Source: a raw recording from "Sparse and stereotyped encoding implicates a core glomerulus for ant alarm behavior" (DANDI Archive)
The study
The authors use two-photon microscopy to record odour-evoked calcium responses in the antennal lobe, the brain's first smell centre, of living clonal raider ants (Ooceraea biroi). They ask how alarm pheromones are represented across glomeruli, and how alike this is between individuals. Other recordings use other alarm pheromones, general odorants or paraffin oil as negative control.

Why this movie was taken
It is one recording of that collection, not chosen for what it shows. A worker 92-99 days into adulthood received 48% 6-methyl-5-hepten-2-one from 2.3 to 7.3 s. Olfactory sensory neurons express GCaMP6s, which brightens as calcium rises; their axons end in the glomeruli. Right antennal lobe; up is lateral and right is anterior, but the picture may be rotated or mirrored. Left panel: fluorescence, dim planes brightened. Right panel: rise over the first two volumes, black (0% or less) to white (+150%); falls are not shown, and movement or depth drift can cause speckle, patches or bright edges. Both panels are maximum projections of 8 planes, 15 µm apart, at depths of 35-140 µm, so depth is lost. 40 volumes, about 1.2 s apart, 0-47.18 s; 0.385 µm per pixel. Sideways movement was cancelled in each plane; bleaching was not corrected.

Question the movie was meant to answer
Does calcium in the antennal lobe change when this odour is given and, if so, where, when and for how long?

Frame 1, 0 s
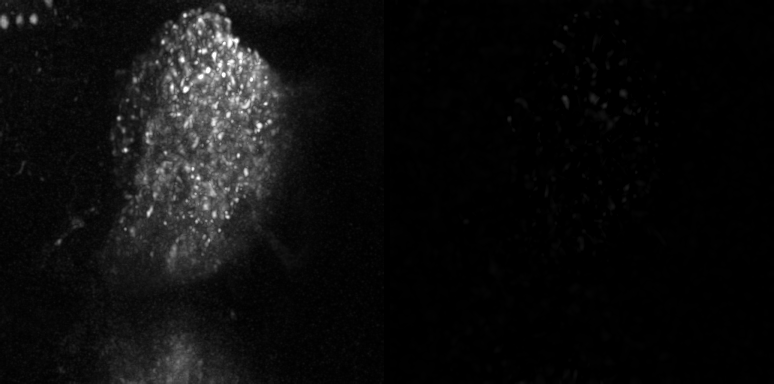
The antennal lobe is resting before the odour arrives, with its sensory axons holding only their baseline calcium. Olfactory sensory neurons run from the antenna into this lobe, and in insects generally those expressing the same receptor converge on one or a few glomeruli, where they excite projection neurons and local interneurons. Clonal raider ants have about 500 glomeruli, so an odour can be encoded by which of them become active. Here only the sensory neurons carry GCaMP6s, so the movie reports their axonal calcium, which rises when spikes open calcium channels and drives transmitter release; the neurons downstream stay unseen.

The axons fill an elongated, densely speckled neuropil, whose bright puncta are probably terminals or axon bundles rich in sensor; brightness at rest does not by itself mean activity. Glomeruli stacked in depth overlap, so their borders are hard to trace. The rise map is nearly empty, as it must be when this volume helps define the baseline, and its faint specks are most likely noise or slight movement.

From 2.3 s, 6-methyl-5-hepten-2-one, an alarm pheromone in various ants, will test whether matching receptors excite a few glomeruli, many, or none.

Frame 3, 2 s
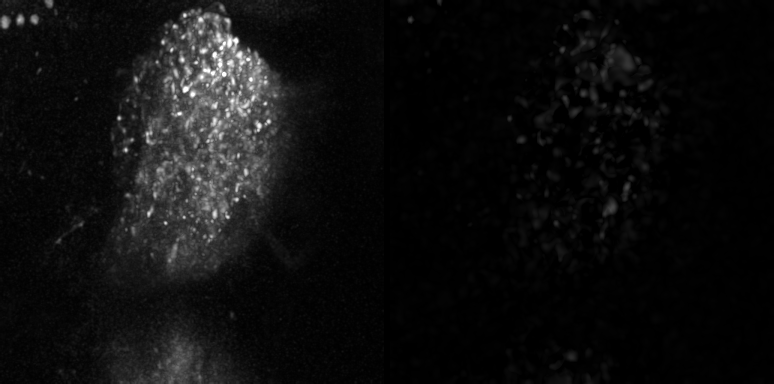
The sensory axons show no convincing odour response yet, which fits the timing: the valve has only just opened, and the odour must still reach the antenna, bind receptors and trigger spikes before GCaMP6s, which itself takes a few hundred milliseconds to brighten, can report calcium in the terminals.

Faint, small rises are now scattered through the whole lobe, and a few also appear in the separate fluorescent tissue beyond its medial end and in bright spots outside it. Receptor-specific excitation should instead brighten whole glomeruli. The bright puncta have also subtly changed pattern, so a slight depth shift is the likelier cause, and this is the first volume not included in its own baseline, so more speckle is expected.

Two smoother patches, a broad one near the lateral end and a smaller one further medially, are closer to what a glomerulus might give. They could be the first calcium entry, but only sustained growth while the odour is on would show that.

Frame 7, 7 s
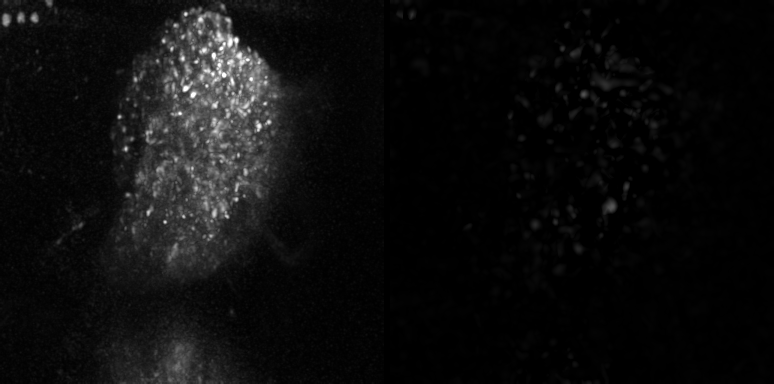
The sensory axons at one site in the middle of the lobe may just be starting to take up calcium as the odour pulse ends. Their fluorescence is flat until about 5 s, then creeps up by roughly a tenth against the surrounding neuropil between 6 and 7 s, appearing only as a faint smudge in the rise map. One volume this weak is a hint rather than proof, but odour must travel from the valve to the antenna before receptors can open and spikes reach the lobe, so a start several seconds after the valve opened is plausible.

Elsewhere there is no strong, widespread excitation, so most receptor types in view apparently respond weakly or not at all, though rises diluted by overlap in depth, or falls, could be missed.

The compact medial patch is brighter than this new site, but it was already raised at 2 s, before the odour could have acted, and it has held about the same level since. The fine pattern of puncta also changed at 2 s and has not returned, so a depth shift explains that patch better. The broad lateral patch changes shape and fades with the odour still on, which also fits shifting tissue.

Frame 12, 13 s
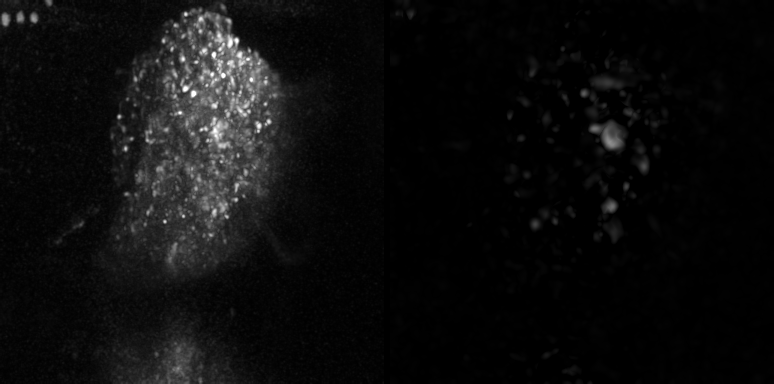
A single glomerulus-sized patch of sensory terminals in the middle of the lobe now shows a clear calcium rise. It stands out at 8 s, grows steadily to about 50% above rest by 13 s, and its terminals brighten in the fluorescence view while the surrounding neuropil slowly dims. The patch is about 9 µm across and first shows as a rim, perhaps because terminals concentrate at a glomerulus's edge. A small adjoining patch joins by 10 s, a faint one slowly emerges further medially from about 10 s, and another appears anteromedially at 13 s.

The odour is the likeliest cause. In a repeat recording of the same ant and odour, a rim-shaped rise begins at nearly the same place at 7 s and fills in the same way, with a faint medial patch again following. Another alarm pheromone given to this ant also first excites glomeruli, different ones, at about 7 s, so the delay probably reflects odour travel to the antenna rather than chance firing.

GCaMP6s loses its signal within about a second once calcium falls (PMC5138832), so growth after valve closure means calcium is still entering. The compact medial spot changes little after odour offset, and the broad lateral patch waxes and wanes.

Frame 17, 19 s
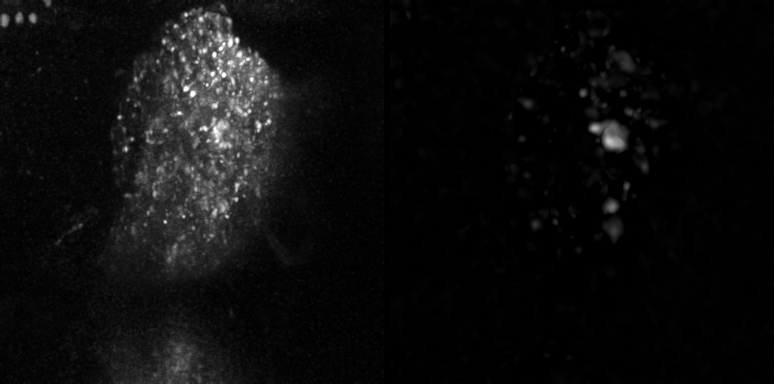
The sensory terminals in the central patch keep gaining calcium, reaching about 70% above rest by 18-19 s, some 12 s after the valve closed. The medial side brightens most and the rest less, so the patch may be two glomeruli overlapping in depth, or one cut unevenly by the imaging planes. The small adjoining patch also brightens, and the faint patch further medially keeps climbing slowly, as a second, weakly driven glomerulus might.

Because GCaMP6s would have dimmed quickly without continued calcium entry, these axons are probably still firing. A long tail is not unusual: in moths, pheromone-sensitive neurons can stay active long after a pulse, with odour clinging to tubing or to the antenna as suggested causes (PMC11449909). Lingering odour or receptors that switch off slowly could therefore sustain this. The same slow growth in the repeat recording of this ant makes chance firing or local drift unlikely explanations.

The anteromedial patch dims, so it does not share this growth. The compact medial spot fluctuates without trend, and the broad lateral patch again changes shape, so most receptor types still show no convincing excitation.

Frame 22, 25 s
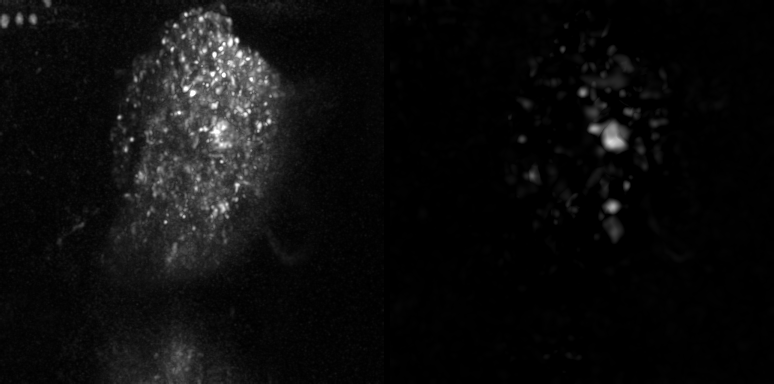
The sensory terminals in the central patch dip briefly and then climb again, so calcium entry still slightly exceeds removal almost 18 s after the valve closed. The patch slips by a few per cent of its resting level at 21-22 s, most on its medial side, then rises to about 80% above rest at 25 s; growth is slower than before but has not stopped. The medial side remains strongest and the middle brightens too, while the anterolateral part stays dimmer. The small adjoining patch holds roughly steady.

Most small rises elsewhere also weaken at 21 s and return by 22-25 s, when faint marks appear outside the lobe. This shared swing suggests slight tissue movement, which probably explains much of the central dip as well. The puncta meanwhile match their starting pattern less and less, so the lobe is also drifting slowly in depth. A new posterior patch that emerges between 22 and 24 s comes too late to follow the pulse directly and may belong to that drift.

The compact medial spot dips and recovers with the shared swing. Its more medial neighbour, which began rising at about 10 s, holds a modest rise and fits a weak, slow odour response better.

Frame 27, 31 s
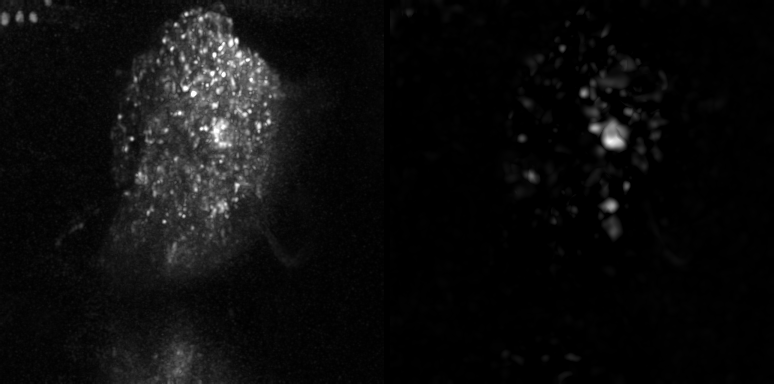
The sensory terminals in the central patch now nearly level off, with calcium about 88% above rest some 24 s after the valve closed and no sign of recovery. Bleaching would only lower this signal, and the surrounding neuropil does dim slowly, so bleaching cannot create the rise. Calcium entry and removal must be close to balance, probably because these axons keep firing and therefore keep releasing transmitter onto neurons we cannot see.

The medial side becomes slightly brighter and the other parts creep up with it, so the whole patch still behaves as one active unit. The small adjoining patch holds its rise, and the faint medial patch stays near its highest level.

Elsewhere the small rises flicker without spreading, the late posterior patch persists, and a strand outside the lobe faintly comes and goes. The puncta keep departing from their starting pattern, so slow depth drift continues and probably accounts for many of these marks. Neither the central nor the faint medial response ends with the 5 s pulse; lingering odour or slow receptor shut-off would explain this best, although drift may still be distorting their size.

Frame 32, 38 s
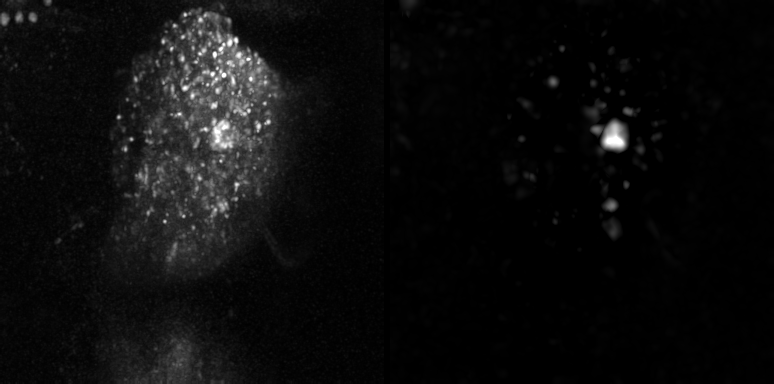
The sensory terminals in the central patch still hold high calcium about 30 s after the valve closed, and their signal moves upward in steps. It rises briefly at 33 s, slips back by 35 s, then brightens abruptly at 38 s to about 113% above rest, when the dimmer anterolateral part also fills in. The brightest medial parts now reach the top of the display, so their true rise may be larger.

The jump at 38 s is probably at least partly tissue movement rather than a fresh burst of firing. In that volume many small rises elsewhere, including the broad lateral patch and the posterior patch, fade, the adjoining patch dims, and the puncta begin to return towards their starting pattern. A lobe moving back in depth could bring the active glomerulus more fully into an imaged plane while removing false rises from inactive tissue. A real increase in firing cannot be excluded.

A small round spot in the posterolateral lobe emerges around 34-35 s, far too late to follow the pulse directly; drift is likelier. The compact medial spot fluctuates, and its fainter medial neighbour declines slightly. The persistence of the central signal remains the main finding: these axons have not returned to rest.

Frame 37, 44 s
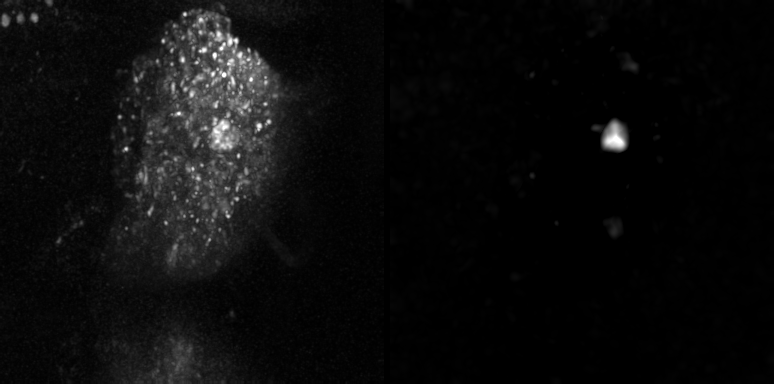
The sensory terminals in the central patch still hold high calcium almost 37 s after the valve closed, while nearly every other small rise vanishes. Their signal peaks at about 118% above rest near 39 s and eases to about 104% by 44 s. The surrounding neuropil dims as well, so bleaching may account for some of this, and it is no clear recovery; the axons are probably still firing.

The other rises drop together between 38 and 39 s and mostly stay absent. The puncta across the lobe then match their starting pattern better than at any time since about 7 s, so the tissue has apparently moved back towards its original depth. Rises that disappear on this return, such as the compact medial spot, were mostly drift rather than neurons falling silent together.

The central rise survives, which is strong evidence that it is real calcium: the tissue now lies closer to where the baseline was taken, yet the patch stays bright. The faint medial patch also survives, though dimmer, which supports a weak response there. The adjoining patch shrinks to a small remnant, so drift probably supplied much of its earlier rise, although falling calcium could add to its fading.

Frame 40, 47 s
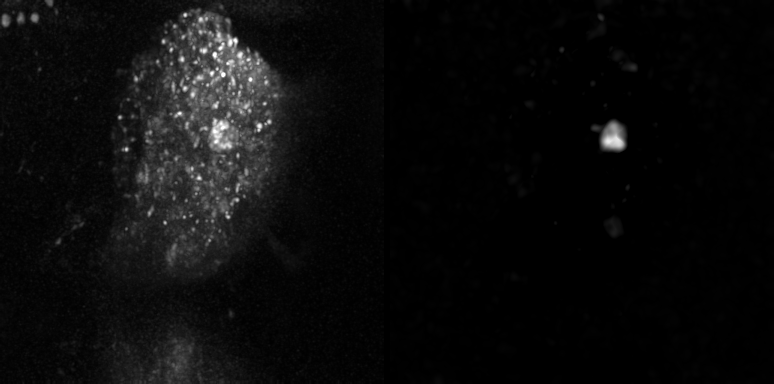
The sensory terminals in the central patch still hold about 95% more fluorescence than at rest as the recording ends, about 40 s after the valve closed. Their rise dims slightly, first in the middle and lateral part and then, in the last volume, in the brightest medial part. Calcium removal may be starting to exceed entry, but the dip largely disappears when compared with the dimming neuropil around it, so bleaching or slight movement could explain it. The small adjoining patch and the faint medial patch barely change at their low levels.

Overall, 6-methyl-5-hepten-2-one most likely excites one central glomerulus-sized patch strongly and persistently, and a faint medial one weakly. The strong rise starts near odour offset because the odour probably reaches the antenna late. A repeat in the same ant shows both patches at nearly the same places and times, and its central patch also stays high to the end, so chance firing is a poor explanation. Lingering odour or slow receptor shut-off probably sustains the calcium. Recording for minutes would show recovery, measuring odour at the antenna would separate those two causes, and a paraffin oil trial would test whether the solvent or air puff contributes.

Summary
Olfactory sensory neurons carry odour signals from the antenna into glomeruli of the antennal lobe. Their spikes let calcium into the terminals, which drives transmitter release and brightens GCaMP6s. At 0-2 s the lobe was at rest, and through most of the pulse (2.3-7.3 s) the axons showed no strong, widespread excitation. One glomerulus-sized patch, about 9 µm across in the middle of the lobe, began to rise faintly at 6-7 s and stood out from 8 s. Its signal reached about 50% above rest at 13 s and 70% at 19 s, crept up to about 90% by 30 s, stepped up at 38-39 s and was still about 95% at 47 s. A faint medial patch rose from about 10 s, peaked at about 23 s and was low by the end. The lobe drifted slowly in depth until about 36 s and then moved back towards its starting position. Most small rises vanished on that return, so they were probably drift, whereas the central and faint medial patches survived. Most receptor types in view showed no convincing excitation.

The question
Yes: calcium rises in one central glomerulus-sized patch, and weakly in a faint medial one. The central rise is absent at 0 s, faint at 7 s, clear from 8 s and strong at 25, 38 and 47 s; it lasts about 40 s and has not recovered when recording ends. The odour is the likeliest cause. A repeat in the same ant shows the same two patches starting at similar times, and rises in the other recordings examined, from this and other ants, also begin at about 6-9 s, so the late start probably reflects odour travel to the antenna. Drift alone is unlikely because the patch stays bright after the tissue moves back. No paraffin oil control was compared, so a solvent or air effect is not excluded. Falls and weak responses hidden by depth overlap could be missed.

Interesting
First, the central signal keeps growing for over 10 s after the valve closes and then persists. The repeat does the same, so I am confident of the persistence, but not of its cause: odour may linger, as adsorbed pheromone can in moth experiments (PMC11449909), or receptors may shut off slowly. In the 4-methyl-3-hexanol recording of this ant other glomeruli largely recover within 47 s, so persistence is not a general fault of the sensor. Measuring odour at the antenna and recording for minutes would help.

Second, the response is sparse and repeatable. With about 500 glomeruli in this ant (PMC11265976), one strong and one weak patch could identify this pheromone, while 4-methyl-3-hexanol raises calcium at other sites in the same ant. That comparison is incomplete, because in that recording the central site starts already bright and then fades, which could hide a rise. Longer rests between odours would test it.

Third, the parts of the central patch differ: the medial side leads by 25 s, while the anterolateral part fills in only at 38 s, as the tissue starts to move back. In the repeat the lateral part is brightest instead, so depth sampling may explain the difference better than two overlapping glomeruli; confidence is low. Finer depth steps would test it.

